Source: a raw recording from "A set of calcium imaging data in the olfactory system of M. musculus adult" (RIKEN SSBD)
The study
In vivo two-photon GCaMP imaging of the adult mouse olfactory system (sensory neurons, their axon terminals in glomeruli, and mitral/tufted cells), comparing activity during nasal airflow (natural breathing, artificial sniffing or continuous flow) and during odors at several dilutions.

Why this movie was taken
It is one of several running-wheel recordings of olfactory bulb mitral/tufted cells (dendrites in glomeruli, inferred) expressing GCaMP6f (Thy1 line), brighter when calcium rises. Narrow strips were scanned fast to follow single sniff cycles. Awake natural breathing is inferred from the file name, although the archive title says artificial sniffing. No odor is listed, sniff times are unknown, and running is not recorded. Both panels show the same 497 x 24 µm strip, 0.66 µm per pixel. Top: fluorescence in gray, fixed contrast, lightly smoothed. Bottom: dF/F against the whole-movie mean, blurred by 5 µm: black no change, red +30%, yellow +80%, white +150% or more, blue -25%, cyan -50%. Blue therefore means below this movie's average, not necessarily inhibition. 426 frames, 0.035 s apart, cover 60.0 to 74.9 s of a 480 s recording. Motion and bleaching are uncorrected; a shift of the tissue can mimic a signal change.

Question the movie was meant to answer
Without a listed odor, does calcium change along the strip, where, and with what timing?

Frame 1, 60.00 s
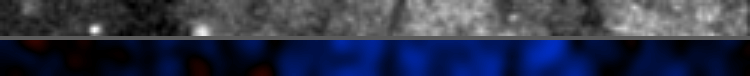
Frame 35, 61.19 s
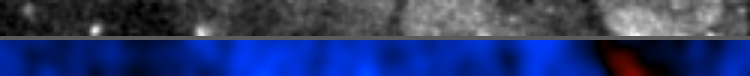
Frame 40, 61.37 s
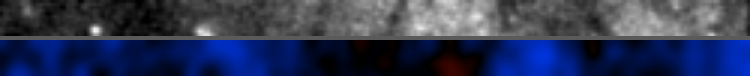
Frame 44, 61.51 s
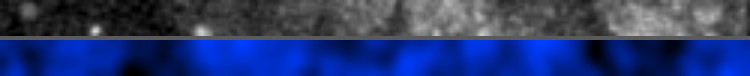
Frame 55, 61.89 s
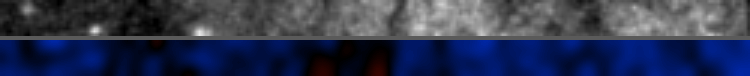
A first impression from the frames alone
A ripple near 6 Hz without a listed odor, strong in some probable glomeruli and nearly absent from others. Seen: dendrites on the dim-end side peak about every 0.15 to 0.2 s (for example 60.21 to 60.88 s and 70.76 to 71.43 s). The bright central patch follows weakly, and the far bright patch and compact spots hardly at all. Known: awake mice sniff at about 2 to 12 Hz and airflow alone can drive the bulb (PMC7378796). Inference: glomeruli may differ in airflow sensitivity, and some may carry each breath as a separate calcium pulse. Strides can share this tempo (PMC7046600).

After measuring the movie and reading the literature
Bulb patches ripple six times a second
With no listed odor, fluorescence along a strip of mouse olfactory bulb pulses about six times a second, one and a half to three times more strongly in some patches than in others and with small timing differences, most likely because breathing drives it, although breathing was not recorded.

What cannot be tested comes first: there is no breathing trace, stride record, blocked naris or calcium-insensitive channel. The cause of the rhythm is therefore inferred.

The rhythm itself is there. In 4 of 6 patches, power near 6 Hz exceeds a peak-free noise model: none of 400 surrogates for three patches, 3 of 400 for the bright center. The speckled and far patches have no significant peak of their own. A stricter-looking model, AR(8), rejects in no patch; because it can mimic a resonance, it says only that the rhythm is irregular. The first reader's listed peaks are present. All three other movies show a rhythm at 5.3 to 6.5 Hz, 0 of 400 surrogates each.

Patches differ. Center, speckled and far patches carry 62, 48 and 35% of the dim-side ripple, and are smaller in 66, 73 and 77 of 88 cycles. 'Nearly absent' is too strong, since the far patch is coherent with the dim side. The center ripples as much in absolute brightness, and the far patch is quiet at slow time scales too. The other movies vary 2.5 to 4.0 fold between bins.

Timing differs by about 20 ms. The left, center and speckled patches are later in 80, 73 and 67 of 88 cycles; the far patch, 58 of 88, is marginal. Row timing shows the method can see 14 ms, and line scanning does not explain the pattern along the strip. A cruder peak count gave weaker support.

Motion is the main danger, because displacement has the same rhythm. It is about 0.2 um, and simulated motion gives at most 0.16% ripple against 1.8 to 5.3%; in the other movies at most 0.8%. It does predict 31% of ripple variance in the center. Compact spots show no clear ripple, but they are noisy.

Breathing is the best explanation, at about 75%. Coherence is higher at 5 to 7 Hz than at 3 to 4.5 Hz, and bulb neurons follow sniffing without odor in awake mice. Strides span 3 to 8 Hz and remain possible. Unequal airflow sensitivity is one of several untested reasons for unequal gain; indicator kinetics, mixed light and room odors are others.

The nearest paper opened, PMC7378796, already reports glomerulus-dependent sniff-locking without odor. The likely source, Iwata and colleagues 2017, was not readable and probably plots these files. What is left is patch-specific gain and phase of single cycles near 6 Hz, seen in 4 of 4 strips of one condition: a good example of a known kind.

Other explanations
(a) In-plane motion: measured shifts applied to the mean image give 0.04-0.16% ripple against 1.8-5.3% here, and 0-0.8% against 1.1-6.4% in the other three. Shifts predict out of sample 6-14% of ripple variance in most patches, but 31% in E; in the other movies' reference bins they predict none to 9% (R2 -0.56, -0.08, 0.09). Below 5% as main cause; contribution to E possible.
(b) Axial motion: background-subtracted brightness of the two spots shows no clear excess (1.07x, 1.20x) and correlates weakly with D (0.22, -0.07). The spots are noisy (4-5%), so evidence is moderate. About 7%.
(c) Strides, via motion or locomotor input: stepping covers 3-8 Hz. Breaths are not phased to strides on a treadmill, so traces could separate them. About 13%; not excluded.
(d) Detector or laser flicker: would be equal in percent or in absolute units everywhere; neither holds. About 1%.
(e) Scan timing: bottom rows appear 13-14 ms ahead of top rows in A, C, D and E, which shows that the lag measure works and that rows are the slow axis. Lag along the strip is not monotonic (A 17, C -1, D 0, E 21 ms), so scanning does not explain it.
(f) Slower calcium or indicator in weak patches: weaker and later fits low-pass filtering, though the lag is about 35-55 degrees at both 0.5-1.5 and 5-7 Hz in E, F and G, which a simple filter predicts poorly. About 20% as contributor.
(g) Out-of-focus light mixing patches: can blur amplitude and phase differences; not tested.
(h) Odorants in room air: not testable.

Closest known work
Nearest: PMC7378796 (opened): GCaMP6f without odor in awake mice; 64.6% of OSN glomeruli sniff-locked by inhalation-triggered average, 90.3% by warped alignment, with variable timing. Same: respiration-locked, glomerulus-dependent activity. Differs: OSN terminals averaged on a sniff trace. Left as possibly new: single-cycle ripple near 6 Hz in M/T strips with patch-specific gain and phase, without a trace to prove breath.
PMC3610170 (opened): awake M/T GCaMP2; rapid sniffing raises fluorescence in clean air and the bulb-wide signal follows respiration. Differs: widefield average, slower indicator.
PMC13116878 (opened): basal activity differs between glomeruli and falls with a nostril plug; cites airflow responses in ~50% (OSN) and ~80% (mitral) of glomeruli with differing amplitudes, possibly from the source paper (not checked). Differs: static ratios.
PMC6597857 (opened): clean-air responses in 22/231 superficial tufted and 0/89 mitral cells at 0.25 Hz, anesthetized.
PMC7707822 (opened) and PMC7046600 (opened): breath-stride independence; stepping 3-8 Hz.
PMC6768483, PMC8059884, PMC6306510: seen in search, not opened.

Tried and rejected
Noise: rejected for A, C, D, E by peak-free and AR(2) nulls, not by AR(8) for any patch. Repeated frames: none. Bleaching: last third 6% brighter than first. Saturation 0.03% of pixels. Assumed detector offsets of 0.02-0.04 increase the contrast between patches. Injecting 20% of the C+D ripple into G made a peak detectable. Data processing: single-plane strips with no projection stated; smoothing in space cannot make a temporal peak but can mix neighbors; the gray display was linearized assuming gamma 0.8; dF/F to the movie mean cannot make a rhythm but does exaggerate E's weakness. The 15 s excerpt was not chosen by me and may not represent 480 s. A check failed and was rerun with another shift estimator. The sign of simulated shift was ambiguous, so both were used in the main movie, with similar results. The first per-cycle lag count used too wide a window and was replaced by phase. Patch borders were judged from brightness.

